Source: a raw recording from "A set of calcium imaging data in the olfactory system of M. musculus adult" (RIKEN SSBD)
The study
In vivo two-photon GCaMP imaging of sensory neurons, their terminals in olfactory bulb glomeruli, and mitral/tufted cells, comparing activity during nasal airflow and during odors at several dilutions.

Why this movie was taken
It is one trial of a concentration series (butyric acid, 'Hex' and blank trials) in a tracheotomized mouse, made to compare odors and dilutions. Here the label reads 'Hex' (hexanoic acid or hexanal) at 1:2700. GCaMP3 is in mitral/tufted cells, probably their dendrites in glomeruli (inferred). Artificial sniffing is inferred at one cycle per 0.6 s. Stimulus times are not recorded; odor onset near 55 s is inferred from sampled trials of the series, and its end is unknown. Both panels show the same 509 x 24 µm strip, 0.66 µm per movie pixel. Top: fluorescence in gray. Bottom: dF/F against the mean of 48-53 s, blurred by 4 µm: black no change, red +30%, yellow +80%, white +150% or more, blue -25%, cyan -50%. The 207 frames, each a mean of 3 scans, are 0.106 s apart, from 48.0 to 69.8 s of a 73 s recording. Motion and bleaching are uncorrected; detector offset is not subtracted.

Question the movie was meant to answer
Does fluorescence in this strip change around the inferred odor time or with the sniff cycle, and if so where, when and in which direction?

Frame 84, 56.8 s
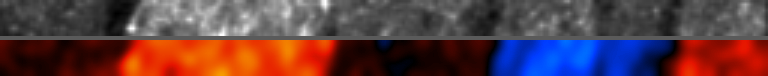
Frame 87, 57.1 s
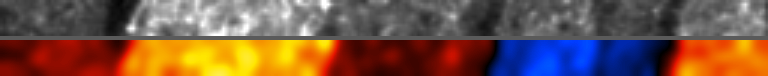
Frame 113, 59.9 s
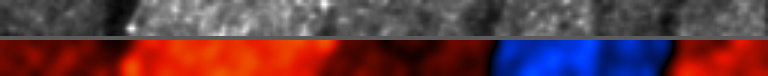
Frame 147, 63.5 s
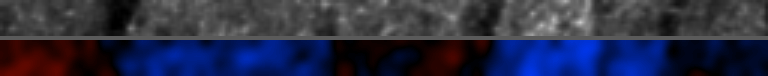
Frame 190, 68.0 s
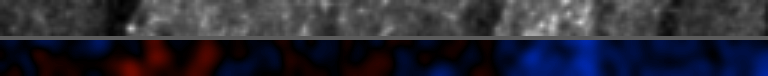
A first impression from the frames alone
At the end of the response, activity is redistributed: weaker responders give their largest pulses as the broad region falls silent. Seen: after its last pulse (61.3 s) the broad region drops to its mean by 62.0 s and then below it. The next sniff near 61.9 s gives the strongest pulses so far in the other three non-suppressed areas, and they are still clearly raised at 62.3 s. Scattered light from the broad region cannot explain a rise while that region is dark. Inference: release from inhibition, a real OFF response, slower odor clearance at other receptors, or a flow transient at valve switching. Earlier notes report the 61.9 s pulse also at 1:100 and a smaller rise in a blank trial, so a valve effect is probably part of it.

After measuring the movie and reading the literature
Weak odor responders surge as strongest falls silent
In one of five trials from one mouse, as the odor response ended, the most strongly responding patch of olfactory bulb skipped a sniff while three weaker patches gave bigger pulses than on the sniffs just before; in one of the three a no-odor trial accounts for the extra, in the other two it does not, and the cause is untested.

The A/C surge at the end of the response is seen in one of five trials, from one mouse, and its cause is untested: there are no odor or flow traces, no repeat at this dilution and no manipulation of inhibition.

Within the Hex 1:2700 trial the handover is real. The broad region B, the strongest responder, makes its last pulse at 61.33 s, decays to its mean by about 62.0 s and falls below it. On the sniff B misses, peaking at 61.86 s, the three weaker excited areas pulse harder than on the preceding sniffs: A 1.86x, C 2.07x, F 1.41x, in every tile of each. F's absolute peak is only marginally its highest, and its mean level is not. Movement, saturation, scattered light and sampling by three-scan averages do not explain it; a small focus change is not fully excluded. Such outliers are rare: 7 in 480 tests, 5 of them at this sniff.

The areas do not share one cause. In the blank, F also gives an enlarged pulse at this sniff (1.87x), as does B, and F repeats it at Hex 1:100 (1.40x). The blank removes F's excess at 1:2700. I infer a change of airflow at the valve switch. A and C are not enlarged in the blank and keep excesses of 0.31 and 0.21 against a null range of about ±0.07. At Hex 1:100 C shrinks and A is nearly unchanged.

B also leads at onset, by about one sniff at 1:2700 (55.20 vs 55.73 s) but by only 0.1 s at 1:100. Odor may therefore reach and leave the other areas later. That explains why they outlast B, but not by itself why their pulses grow; an odor-dependent flow effect may add the rest. Alternatively, B may have been inhibiting A and C. Against that, their pulses do not vary consistently opposite to B's during the odor, though with eight sniffs this is a weak test. A concentration surge is less likely because B shows none, although B may have been adapted.

The nearest paper I opened reports early glomeruli suppressing later ones; OFF responses in other bulb neurons and airflow effects at offset are also known. What is left is a one-sniff handover at odor end that I did not find described. The likely source paper could not be opened.

The deciding tests are repeated trials at 1:2700 and neighboring dilutions with blanks, odor and flow recorded at the nostril, sensory-terminal GCaMP, and silencing of B alone.

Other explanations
Release from inhibition as B falls silent (about 18% as main cause for A and C). For: A and C surge when B is fully silent; at 1:100, where B stays elevated and its pulses return, C does not surge and A hardly does; A and C grow during the odor as B declines. Against: a direct check failed to support it. If B inhibits the others, their pulses should run opposite to B's within the odor; detrended correlations with B over 8 sniffs are A 0.04, C 0.41, F -0.51 at 1:2700 and A -0.10, C -0.42, F 0.40 at 1:100, with no consistent sign (weak, n 8). One trial; growth also fits slow odor build-up.
Odor surge at valve closure (about 12%). For: one sniff, synchronous. Against: B shows none; it would have to be adapted or suppressed, which its undershoot allows.
Pure flow transient without odor (about 10% for A and C; favored for F). Against for A and C: blank pulses not enlarged (0.079, 0.124). One blank only, so a larger transient in this trial is possible.
True OFF response (about 5%). Against: ordinary sniff phase, part of a running train.
Motion, focus, scatter, frame averaging or display (about 5%). Against: checks.

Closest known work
Nearest opened: PMC12236928 (passages): early-activated mouse glomeruli suppress mitral/tufted cells of later ones. Same: an early strong channel and later weaker ones. Differs: within a sniff at onset, not at odor end. Left as new: only the one-sniff handover at the end of the response, seen in one trial.
PMC11908152 (opened, passages): non-monotonic mitral/tufted glomeruli explained by interglomerular inhibition. Differs: steady concentrations; no match for 'offset' or 'rebound'.
PMC3578271 (opened, passages): OFF responses in juxtaglomerular neurons. Same: calcium rise at odor end. Differs: cells responding at offset, not an enlarged late pulse in responding regions.
PMC3610170 (opened, passages): mitral/tufted glomeruli; sniff changes at offset can look like responses. Same: airflow confound. Differs: awake sniff bursts.
PMC8127944 (opened, passages): offset dynamics excluded from analysis.
PMC4219419 (opened, passages): fast on/off tufted kinetics.
PMC3027679 (opened, no match for search words; abstract): nasal flow rate reshapes bulbar odor responses in rat.
PMC6826284 (not opened, abstract only): tests and questions the chromatographic theory; relevant to delayed arrival.

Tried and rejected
Motion or focus jump: none found. Background or scatter: dark gap beside C flat. Sampling of the sniff by 3-scan averages: same-phase sniffs and a sinusoid fit keep the surge. Chance: 7 hits in 480 tests, 5 at this sniff. Pulse window: three windows picked the same extrema, a weak test. Blank correction: removes F's surge at 1:2700, not A's or C's; at Hex 1:100 subtraction leaves small excesses in F (0.113) and A (0.096). Sniff-by-sniff opposition of A, C, F to B: no consistent sign. The first reader's '61.9 s pulse also at 1:100' holds for F, D and E, not C, and hardly for A. Opening file 20 was refused.

